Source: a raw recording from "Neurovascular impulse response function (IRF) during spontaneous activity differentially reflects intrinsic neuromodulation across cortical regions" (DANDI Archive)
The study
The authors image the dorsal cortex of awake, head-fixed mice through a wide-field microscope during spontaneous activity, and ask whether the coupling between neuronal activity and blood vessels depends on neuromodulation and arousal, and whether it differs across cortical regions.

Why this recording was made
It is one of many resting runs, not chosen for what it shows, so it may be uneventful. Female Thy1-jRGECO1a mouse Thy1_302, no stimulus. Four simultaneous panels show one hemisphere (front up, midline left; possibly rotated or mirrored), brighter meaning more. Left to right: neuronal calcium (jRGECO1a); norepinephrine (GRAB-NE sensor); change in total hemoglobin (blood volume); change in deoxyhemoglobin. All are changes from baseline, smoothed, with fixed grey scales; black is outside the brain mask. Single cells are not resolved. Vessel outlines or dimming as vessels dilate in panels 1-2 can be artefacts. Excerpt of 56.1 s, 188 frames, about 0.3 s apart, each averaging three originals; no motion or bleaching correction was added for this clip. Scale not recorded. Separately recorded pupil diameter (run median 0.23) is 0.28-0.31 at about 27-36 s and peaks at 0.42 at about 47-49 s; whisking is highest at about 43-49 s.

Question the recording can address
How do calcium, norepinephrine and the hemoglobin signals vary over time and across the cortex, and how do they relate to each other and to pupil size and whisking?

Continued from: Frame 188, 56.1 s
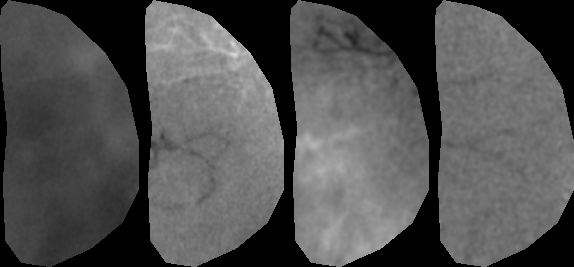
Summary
Excitatory cortical neurons fire in brief regional bursts, and vessels respond to them while also following a faster drive shared across the cortex. Assemblies switch on and off within about a second, often posterolaterally (8.4, 18.0, 41.4, 51.0 s). Broader bursts come at 3.6, 15.0-16.8, 27.9-28.8, 32.4-34.5 and, strongest, 45.3-48 s.

Several bursts are followed by blood-volume rises over the same tissue: 4.5, 7.5, 17.1, 29.4, 34.8 and 46-49 s, about 0.3-1.2 s after the calcium peak in the clearest cases and up to about 3 s after firing began. In the last, deoxyhemoglobin falls most in the active medial tissue, so supply probably exceeds oxygen use.

Blood volume also rises and falls about every 3.3 s, often without a matching burst. After the deeper troughs (18.6, 25.5, 30.6, 51.3 s) deoxyhemoglobin surges, then clears from tissue before veins, which fits reduced and restored inflow, though movement or crosstalk may exaggerate it. Abrupt venous losses (15.0, 27.9, 44.7 s) look more like pressure changes or movement. GRAB-NE mirrors these fast swings, but beneath them it follows the pupil.

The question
The movie answers much of it, for one mouse and 56 s. Calcium and blood volume carry regional patterns on a shared signal; deoxyhemoglobin is almost entirely shared (98% of its variance). Coupling differs by region: blood volume follows calcium by 0.6-0.9 s in central and medial cortex (r about 0.6-0.7) but hardly at all in anterior and lateral cortex (r near 0). Without the 44-50 s episode the central correlation weakens to about 0.3-0.5. Deoxyhemoglobin falls with calcium at almost no delay everywhere (r about -0.7), too early for ordinary washout alone, so a shared state, breathing or optical crosstalk probably contributes.

Calcium tracks whisking (r = 0.79 over 2.2 s steps) more than pupil size (about 0.4). Raw GRAB-NE opposes blood volume (r = -0.84) and does not track the pupil (r about 0.1). Once hemoglobin is regressed out, it does: r = 0.85, and 0.78 without the strongest burst. The same holds in another recording of this mouse (0.81) and in two other mice (0.84, 0.60). Norepinephrine therefore probably rises with arousal, stays raised after neurons quiet near 50 s, and is hidden by absorption. Whether it constricts vessels here remains open, since the correction itself uses hemoglobin.

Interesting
1. Blood-volume troughs come every 2.7-3.6 s from 2.1 to 25.5 s, faster than typical 0.1 Hz vasomotion. Single breaths are too fast (about 2.5 Hz in awake mice, PMC6893036), but drifting breathing rate, which alters cortical oxygenation in that work, or blood pressure could drive them. In awake mouse visual cortex, large fluctuations shared over wide areas correlate with pupil size (PMC4922613). I am confident of the swings, not of their cause. Recording respiration and arterial pressure, with a non-absorption flow measure such as laser speckle, would test this.

2. A lateral branch fills toward an active anterior-central focus at 4.5, 29.4 and 34.2 s and again in the strongest burst, at times while surrounding cortex loses blood. Dilation may be conducted upstream along an artery, as whisker-free stimulation studies can only suggest here; retrograde dilation of pial arteries is known in awake mice (PMC7481125). Confidence is moderate. Two-photon diameter imaging along the branch, with focal optogenetic activation and disrupted endothelial conduction, could test it.

3. Anterior cortex repeatedly holds less blood than posterior cortex (27.9-28.8, 31.8-33.6, 45.3-48.6 and 54.9-56.1 s), mostly around broad bursts. Blood may be redistributed between arterial territories, regional tone may differ, or movement may tilt the signal. Confidence in the pattern is moderate, in the cause low. Regional flow imaging and adrenergic blockade, with a ligand-insensitive control sensor, could separate these.

